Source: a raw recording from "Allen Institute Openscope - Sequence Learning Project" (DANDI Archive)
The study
Head-fixed mice on a running wheel passively watch three 2 s greyscale natural movie clips (A, B, C) while a multi-plane two-photon microscope images four visual cortical areas at two depths each. Training sessions repeat A-B-C for 50 min, then show 20 min of random order. The study asks whether cortical neurons come to predict a learned sequence, and whether this is common to several areas.

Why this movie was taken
One excerpt of many, not chosen for its content; it may be uneventful. It comes from the random-order part of a training session (two earlier ones on record), 59 min in. Awake male mouse 680787, 102 days old, Cux2-CreERT2;Camk2a-tTA;Ai93: GCaMP6f in upper-layer excitatory neurons, brighter when a cell fires. Lateromedial visual cortex (LM), 247 µm deep, one plane. Left: fluorescence; right: dF/F against each pixel's median in this clip, 0 to +33%; flickering speckle is noise. 142 frames over 59.26 s (about 0.42 s each, 4 raw frames averaged); 1.19 µm pixels; motion-corrected, smoothed. Recorded running speed is 0 throughout. Onsets (s): A -1.2, 6.8, 20.9, 30.9, 38.9, 44.9, 46.9, 50.9, 58.9; B 0.8, 2.8, 10.8, 22.9, 24.9, 34.9, 54.9; C 8.8, 12.8, 28.9, 32.9, 36.9, 52.9, 56.9; grey 4.8, 14.8, 16.9, 18.9, 26.9, 40.9, 42.9, 48.9.

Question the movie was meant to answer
Which cells, if any, change in brightness, when, and is there any relation to the clips or grey screen?

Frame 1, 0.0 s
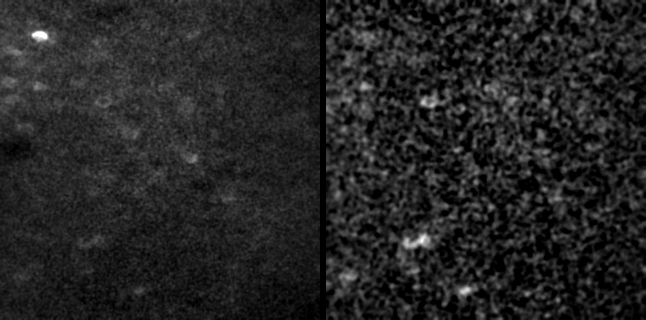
These are excitatory pyramidal-type neurons of upper cortex in LM, a higher visual area that receives much of its input from primary visual cortex. At 247 µm the Cux2-labelled cells probably sit in deep layer 2/3, near layer 4. When such a cell fires, calcium enters through voltage-gated channels and binds GCaMP6f. The signal rises within a frame or so and usually fades over about a second, so it reports bursts better than single spikes. Natural clips should drive the few cells whose preferred features they contain. Random order removes the learned A-B-C context, so repeated responses to one clip can be separated from spontaneous firing.

The mouse is still and 1.2 s into clip A, and activity is sparse. Two adjoining somata and another cell near the bottom of the field stand clearly above their own medians, with a ring-shaped cell higher up more weakly active. Its dark centre fits GCaMP being kept out of the nucleus. The brightest soma, near the upper left corner, shows no matching dF/F rise, so its brightness is probably high expression, a filled nucleus or sustained calcium rather than a burst now. With no earlier frame, clip A cannot yet be credited with these signals; later A onsets will test that.

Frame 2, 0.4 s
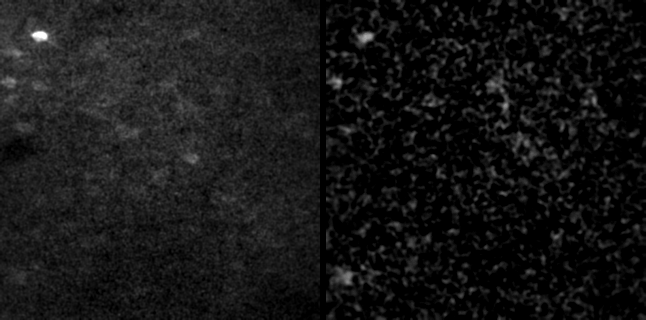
The cells that stood out at the start have dropped back together while clip A is still playing, probably because brief firing has ended. The adjoining pair and the cell near the bottom of the field fall to background within one 0.42 s frame, and the ring-shaped cell almost does. GCaMP6f can clear this quickly after a few spikes: its single-spike decay in mouse visual cortex is about 0.14 s (PMC6664352). The whole field also dims by about 4%, almost equally everywhere and with the cells staying in place, which fits a shared fall in neuropil signal better than a large change of focus. A small axial shift is not excluded, so the earlier reading of these cells as firing keeps some doubt.

The brightest soma, nearly flat before, now rises by about 15%, as does a cell at the left edge, 1.6 s into A, and a cell near the lower left corner stays raised. These rises go against the dimming field, so weak bursts are likely. Neither new rise follows a clip onset.

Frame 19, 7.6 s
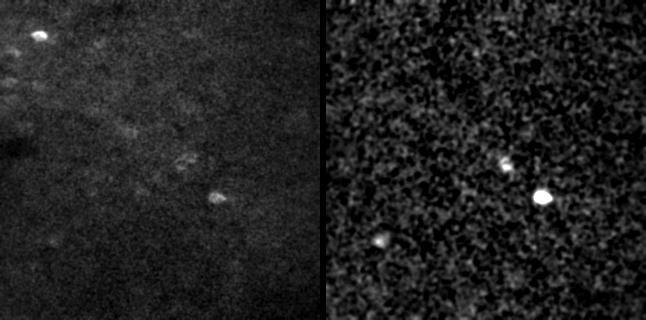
Firing in LM stays sparse and passes from cell to cell, with different neurons active at different moments. During the first B clip one soma near the left edge rises weakly (1.7 s). A right-edge cell is up as the second B starts (2.9 s). A lower-right soma then gives the strongest burst of that B, up about 50% at 3.8 s, 1.0 s into the clip, and half faded at 4.2 s. It was silent in the first B, so B does not drive it every time.

At 5.0 s, just after grey onset, the brightest soma and its proximal processes rise strongly from a flat baseline at 4.6 s while the rest of the field dims, so a burst is more likely than a focus shift. It is back near baseline by 5.5 s. It could be an off-response or a response to any change of screen. High expression may still explain its steady brightness, but this cell can fire.

The field is quiet late in grey. Now, 0.8 s into A, three cells are up: a strong one right of centre that began rising 0.3 s into A, a weaker neighbour beside a persistently visible soma, and one at lower left. Clip A may drive them, but one A onset cannot show it. The near-bottom cell from the previous A is silent, though this is an earlier moment in the clip.

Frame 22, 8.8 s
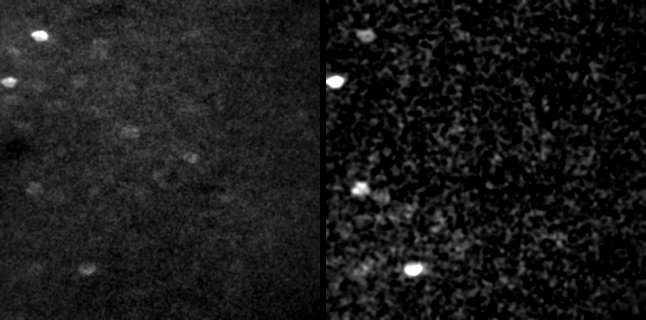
Firing has passed to a different set of LM neurons. The three cells active early in clip A have almost all returned to background by 8.0 s; the strong one right of centre falls from about 60% to under 10% in one frame. The field as a whole does not change over that frame, so these cells probably stopped firing rather than left the focal plane.

A left-edge soma starts to rise at 8.0 s, about doubles its brightness at 8.4 s, 1.6 s into A, and is fading now. This staged course, with what may be a faint process at the peak, fits a burst. A top-edge cell is also active at 8.0 and 8.4 s. A cell near the bottom, different from the one up at the start of the movie, begins to rise at 8.4 s and is strong now, with a weaker one at left and a slight rise in the brightest soma. Clip C is only just starting, so these last rises more likely reflect late A, the screen change or spontaneous firing than the content of C.

The 8.0 s frame matches the movie's first frame, 1.2 s into A, yet the adjoining pair and the first near-bottom cell are silent, which weakens A as their cause. The left-edge soma is the same cell that rose weakly 1.6 s into the previous A, so it is a candidate for late-A tuning.

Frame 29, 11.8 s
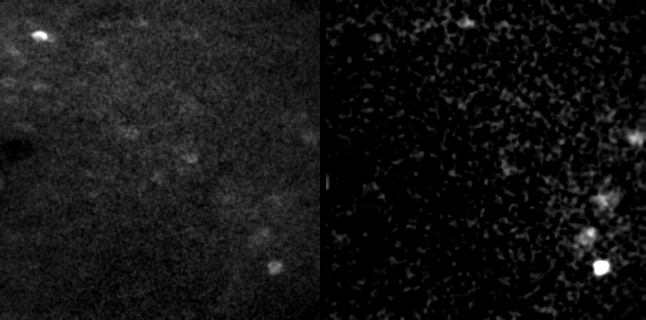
LM neurons let calcium fall during clip C, then a clustered group becomes active during clip B. The left-edge soma declines stepwise from 8.8 s and is still faintly up at 10.1 s, while the near-bottom cell and the weaker left cell are nearly gone by 9.7 s. These separate, gradual time courses fit GCaMP6f clearing after bursts better than a shared focus shift. The brightest soma peaks at about 24% some 0.4-0.8 s into C. The cell right of centre that burst early in A rises again late in C, so it is not A-selective.

Two weak rises at B onset coincide with field-wide brightening and vanish by 11.3 s, so they are not secure. Now, 1.0 s into B, one lower-right soma rises by about 60% within a frame, with two more diffuse neighbours, a right-edge cell and a weak top-edge cell. Dimming on the opposite side suggests that tilt or local neuropil may contribute to the diffuse ones. The strong soma is the same cell that burst at 3.8 s, and both bursts came 1.0 s into B with none outside B so far, which makes it a good candidate for a feature of that moment in the clip.

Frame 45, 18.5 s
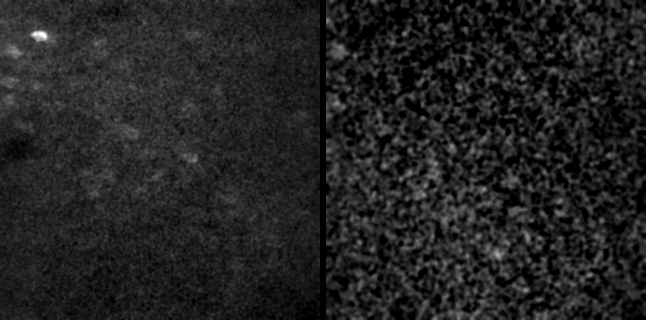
LM neurons fall nearly silent once the screen turns grey, consistent with their firing depending on clip content. Before that, late in B, an upper-left soma fires strongly: it starts at 12.2 s, is up about 45% at 12.6 s, 1.8 s into the clip, and has largely faded at 13.0 s. The lower-right soma decays stepwise over the same frames and is essentially gone by 13.0 s, as expected of GCaMP6f after a short burst. In C, a single soma left of the midline in the upper field starts about 1 s into the clip, peaks at 14.3 s and is down by 14.7 s. A top-edge cell is up 0.3 s into grey, but it was already rising late in C.

The brightest soma rises modestly, about 14%, at 14.7 s, right at the change from C to grey, and is back to baseline one frame later. A response to the screen change is possible, but this rise is far smaller than the one at the previous grey onset.

No soma clearly fires at 16.4 or 17.2 s. Now, still in grey, dF/F rises diffusely across the whole field, with only weak spots at the left edge and lower centre. Nothing changes on the screen then, so shared spontaneous input to neuropil is the likely source; a small axial movement could also contribute.

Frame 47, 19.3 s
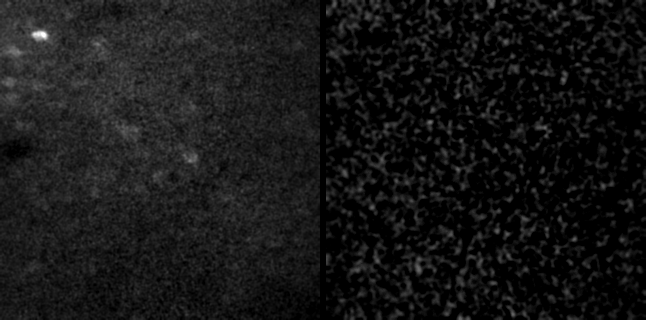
LM neurons stay essentially silent through continued grey, while the neuropil around them brightens and fades as one. The rise reaches about 6% of total fluorescence at 18.9 s, strongest in the lower field, falls by about 5% within a frame at 19.3 s and is slightly below the median next. The cells keep their places and pattern, and the dark profile at the left edge, probably a blood vessel, is no deeper than usual, so there is no sign that the focal plane moved. GCaMP6f decays in roughly 0.14 s after a single spike (PMC6664352), so a fall this fast is within reach of neuropil made of many briefly active axons and dendrites. Spontaneous shared input in a still, awake mouse is therefore the better reading; a very small axial shift is not excluded.

The weak left-edge and lower-centre spots of 18.5 s do not persist, nor do faint lower-left ones at 18.9 s, so none is a secure burst. The grey "onset" at 18.9 s follows grey, so the retina sees no change there, and no soma responds.

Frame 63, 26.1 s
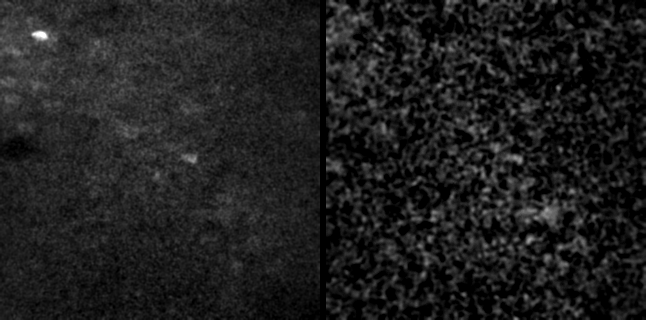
LM neurons become active again once clips return, with firing passing between cells rather than recruiting one group. The field is dimmest at 20.6 s, late in grey, and recovers by 0.5 s into A as the near-bottom cell of the movie's first frame fires again (21.0 s). Returning visual input to neuropil would explain the recovery, though the field dims briefly again at 22.3 s.

At 22.7-23.1 s, as A gives way to B, the brightest soma and a proximal process rise together, as at 5.0 s. Stronger dimming at 20.6 s brought no such rise, so a burst is likelier. It fires again, more strongly, at 25.2 s, 0.3 s into the repeat of B. Firing here without a grey onset weakens the off-response idea, and three of its bursts now sit within half a second of a screen change.

During the first B an upper-left cell is up at 24.0 s, and the persistently visible soma right of centre rises then and peaks at 24.4 s, 1.5 s into the clip; by 24.8 s both have faded and a cell beside the latter is active. Now, 1.2 s into the repeat, the visible soma is only starting to rise and the upper-left cell is silent. A diffuse rise appears below and right of the visible soma. The lower-right soma that burst in two earlier Bs is silent in this B and the one before, so B drives it unreliably at best.

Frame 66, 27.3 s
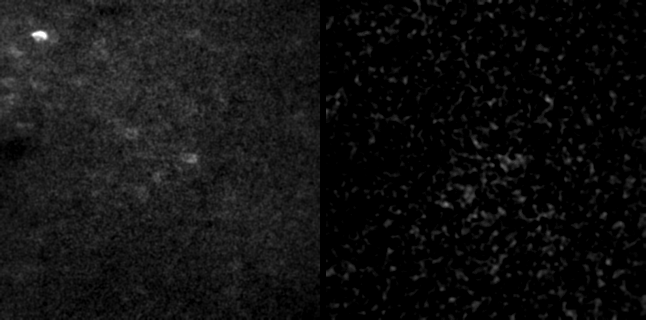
LM neurons fire briefly late in clip B, then fall nearly silent as the screen turns grey. At 26.5 s, 1.6 s into B, the persistently visible soma right of centre rises by about 45%, and a left-edge soma below the late-A candidate rises sharply too. The background stays steady, so bursts are likelier than a focus shift. The visible soma peaked 1.5 s into the preceding B, so it has fired at the same moment in two consecutive Bs. That is what tuning to one feature of the clip would look like, though it rose only weakly or not at all in the earlier Bs. The diffuse rise below it becomes more compact and soma-like. It lies well away from the lower-right soma of 3.8 and 11.8 s, so it adds nothing to the case for that cell.

By 26.9 s, around grey onset, both burst somata have faded steeply and the compact rise is at background. Now dF/F is low across the field, as lost visual drive to neuropil would produce. The brightest soma does not rise although this grey follows B, which weakens the idea that B's end triggered its 5.0 s burst.

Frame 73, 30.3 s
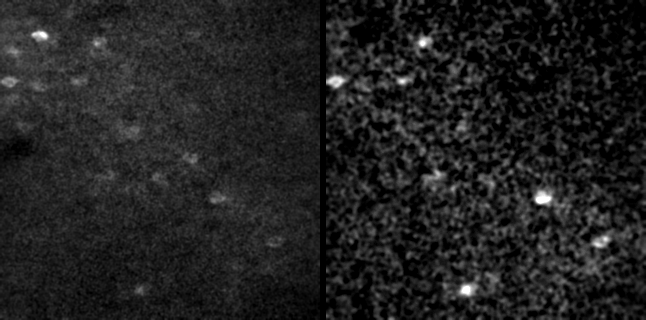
LM neurons stay sparse through grey, then about seven become active together late in clip C. At 27.7 s, 0.8 s into grey, one soma left of centre rises, perhaps with a process, and has largely faded by 28.2 s, so grey does not silence every cell. The field is dimmest at 28.6 s and recovers 0.5 s into C, as it did 0.5 s into an earlier A, which suits returning visual input to neuropil.

Now, 1.4 s into C, somata at the left edge, upper left, right of centre, lower right and near the bottom rise within one frame. The field brightens too, but the cells have not moved and their pattern is unchanged, so shared drive is a better reading than a focus shift; several of these cells have also fired alone before. Two repeat earlier C activity. The strongest, right of centre, also rose 1.3 s into the first C, and a weaker upper-left soma, already slightly up 0.5 s into this C, fired in both earlier Cs, most strongly 1.5 s into the second. Both are candidates for C, though the first also burst early in A. The near-bottom cell is the one active at 0.0 s and again as A began at 21.0 s, and the left-edge soma is the late-A candidate, so neither is A-selective.

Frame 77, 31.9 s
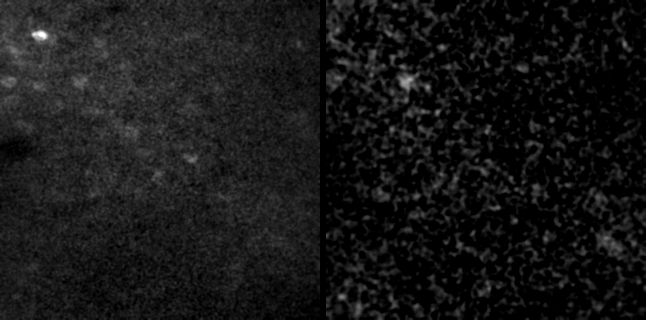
LM neurons let most of the late-C activity go within one frame as clip A takes over, while one cell keeps its calcium raised across the switch. At 30.7 s the near-bottom and far lower-right somata are at background and the stronger upper-left one nearly so, whereas the left-edge soma fades more gradually. The field stays almost as bright, so unequal bursts that ended together explain this better than a loss of focus.

The strongest cell, lower right of the persistently visible soma, halves at 30.7 s, stays raised through 31.5 s, 0.6 s into A, and is gone now. A hold this long needs renewed spikes, which makes real firing likelier. A lower-centre soma starts rising before A, peaks at about A onset and fades, so A did not start it.

At 31.5 s a lower-left cell is also up. This cell and the strongest one are the same two that were active at 7.6 s, 0.8 s into an earlier A. Both are therefore early-A candidates, the lower-left one more cleanly because the other fires in C too. Now, only an upper-left soma rises, diffusely, as the field dims; it is the one that fired in three Cs, so it is not strictly C-selective.

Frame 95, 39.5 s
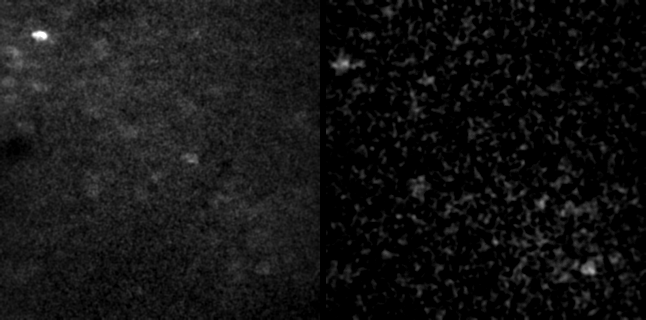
LM activity becomes dominated by the brightest soma, which fires three separate strong bursts around three successive clip changes. It starts late in C (34.5 s), is strong as B begins (34.9 s), reaches the dF/F display limit at 35.3 s and is almost back to baseline at 36.6 s. It jumps to the limit again 0.1 s into C (37.0 s), falls in steps to about 11% at 38.2 s, jumps a third time at 38.7 s, around the change to A, and is nearly down now. Each jump takes one frame and each fall several, the expected shape of GCaMP6f after a burst, so calcium does not simply build up across clips. The field is not consistently bright or dim at these peaks. The cell has now burst just after three of six B endings, but also at A-to-C, C-to-B and C-to-A changes, so the changes themselves fit better than the end of B.

The upper-left C candidate rises again 0.7-1.6 s into this C with a neighbour, its fourth C in a row, but stays silent in the C at 36.9 s. Now, 0.6 s into A, a left-edge cell and a neighbour of the lower-right soma rise. The early-A candidates show no clear strong response, weakening their case.

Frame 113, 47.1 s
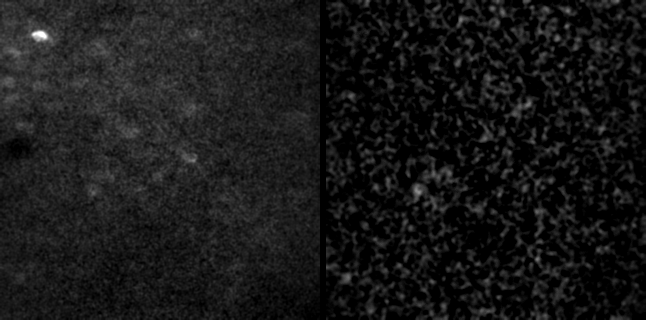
LM neurons fire one clear burst in clip A, fall nearly silent when grey replaces it, and start again slowly when A returns. A soma left of centre is only slightly up at 39.5 s but reaches about 23% at 39.9 s, 1.0 s into A, and is gone by 40.3 s. The left-edge and lower-right somata of 39.5 s are at background by 40.8 s. The whole field then sinks to its dimmest level at 41.2-42.5 s, which suits lost visual drive to neuropil. It recovers by 44.1 s with the screen still grey, so neuropil activity can also return spontaneously.

At 45.4 s, 0.5 s into A, the left-of-centre soma rises weakly, by about 10%; nothing else clearly fires by 45.8 s, and the right-of-centre and lower-left candidates show no clear response, further weakening early-A tuning for them. Now, 0.2 s into a repeat of A, the left-of-centre soma rises again, with weaker rises beside it and in the upper right. It had returned to baseline by 46.7 s, so this is new firing rather than carry-over. Responses in two successive As and a start in the third make it a candidate for A, but it was silent in the As before 38.9 s.

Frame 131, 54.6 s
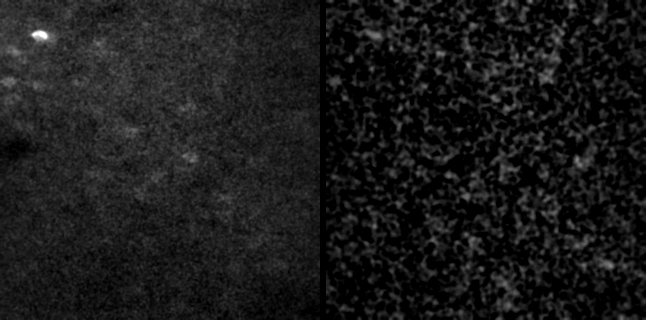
LM neurons fall silent in grey, then fire in a familiar order as A gives way to C. The left-of-centre soma first reaches about 50% at 47.5 s, 0.6 s into the repeated A, making three successive As with a response, and is still up at 48.3 s. A lower-left corner cell rises too. Both have largely faded by 49.6 s in grey, and nothing clearly fires at 50.9 s.

At 52.1 s, 1.2 s into A, the left-edge soma exceeds the dF/F limit and peaks at 52.5 s, about doubling its brightness. At 53.0 s a near-bottom soma, a left soma and a lower-centre one rise within a frame, and the brightest soma follows, peaking at 53.4 s. The first two and the left-edge soma are the same cells, in the same order, as around the 8.8 s A-to-C switch: the left-edge soma peaked 1.6 s after A onset both times, and the other two peaked at the switch. A repeat this exact favours a shared response to late A or the first frames of C over chance. It is not reliable, however: the left-edge soma was silent at 48.3 s, and the A-to-C switch at 32.9 s recruited none of them.

At 53.8 s, 0.9 s into C, the other near-bottom cell, last seen in C at 30.3 s, also bursts. Now, late in C, these signals have almost gone, as GCaMP6f clears.

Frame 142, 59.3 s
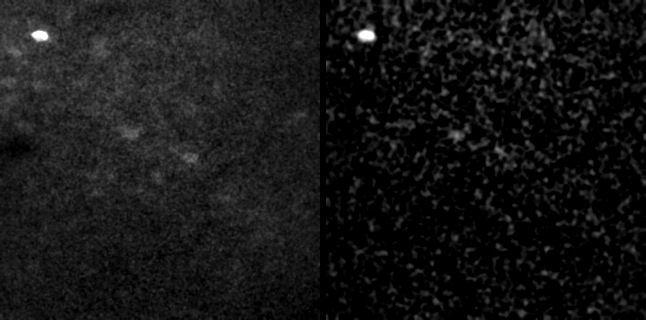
LM neurons fire in sequence late in clip B, then the brightest soma gives a strong burst around the switch to C. At 55.9 s, 1.0 s into B, the lower-right soma rises by about 27%. It is the same cell that burst at 3.8 and 11.8 s, at the same moment in the clip, with no burst outside B, so it is the best B candidate, answering in three of seven Bs. At 56.3 s, 1.4 s into B, two compact upper-left somata rise sharply, with weaker ones beside the brightest soma and at lower left. The one farther from the left edge also fired 1.4-1.8 s into B at 12.2-12.6 s, but late in C at 30.3 s too. The other has no clear earlier late-B burst and does not match the cells of 24.0 and 26.5 s.

By 57.2 s, 0.3 s into C, the brightest soma exceeds the display limit, its proximal process fills, and a right-edge cell joins; it is the cell that was also up just after the first B ended, at 2.9 s. These separate courses favour firing. The process fades by 57.6 s as the field dims, while the soma stays raised into A, consistent with slower somatic clearance or renewed spikes. Screen changes fit this soma better than early C alone, because it has also burst at changes into A, B and grey.

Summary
Excitatory neurons in upper-layer LM fire in brief, sparse bursts. Spiking admits calcium, GCaMP6f brightens, and the signal usually fades within about a second. Activity passed between cells rather than recruiting one fixed group, but several cells fired again at the same moment of a clip. The clearest were a lower-right soma in B (3.8, 11.8, 55.9 s), the left-edge soma late in A (8.4, 52.5 s, each time about doubling its brightness), and a left-of-centre soma in A (39.9, 47.5 s). Grey was much quieter: active spots were about ten times rarer per frame than during clips, and total fluorescence was about 2% lower, which fits lost visual drive to cells and neuropil. Grey was not silent, as a cell at 27.7 s and a field-wide rise at 18.5-18.9 s show. The brightest soma fired repeatedly (5.0, 8.8-9.7, 22.7, 25.2, 34.9-35.7, 37.0, 38.7, 53.4 s, and from 57.2 s to the end). Field-wide brightening and dimming came without sideways displacement or a clear change in the cell pattern, so neuropil activity is a better explanation than large axial movement; small shifts cannot be excluded.

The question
Largely answered for whether and when cells change, partly for the relation to clips. Clips against grey is clear: both firing and neuropil fluorescence were higher in clips, a difference not matched when grey and clip labels were shuffled. For single clips there are candidates. The lower-right soma fired 1.0 s into three of seven Bs and never burst outside B. The persistently visible soma fired 1.5-1.6 s into two Bs running (24.4, 26.5 s). An upper-left soma rose in five of seven Cs, but once in A. A lower-left cell fired 0.6-0.8 s into two As (7.6, 31.5 s), and the left-of-centre soma in three As running. The left-edge, one near-bottom and a left soma repeated the same order across two of three A-to-C switches. Five of some 25 cells tested passed shuffled clip labels at about 1 in 100 or better, more than chance predicts, but each rests on two to five bursts and most presentations failed. Tuning is therefore suggested, not established, and prediction was not tested.

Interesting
First, the brightest soma's bursts cluster within half a second of screen changes (5.0, 8.8-9.2, 22.7-23.1, 25.2, 34.9-35.3, 37.0, 38.7, 53.4, 57.2 s). Its alignment to the 2 s cycle beats almost every time-shifted version of its own trace. It may respond to transitions or contrast. Confidence is moderate, because it failed at more than half of the changes. Aligning its full-session trace to every transition, by clip pair, would test this.

Second, its proximal process brightened with the soma at 57.2 s but faded by 57.6 s while the soma stayed raised. A thin process can clear calcium faster because of its high surface-to-volume ratio. Confidence is low to moderate, since the field dimmed as the process faded and other strong somatic bursts showed little process signal. Faster single-plane imaging with a structural marker would help.

Third, the repeated order at two A-to-C switches is what a learned A-B-C sequence could shape, either as a response to late A or to the unexpected C. Confidence is low: the switch at 32.9 s recruited none of these cells. Comparing A-to-C with A-to-B and A-to-grey over the whole random block would separate them.

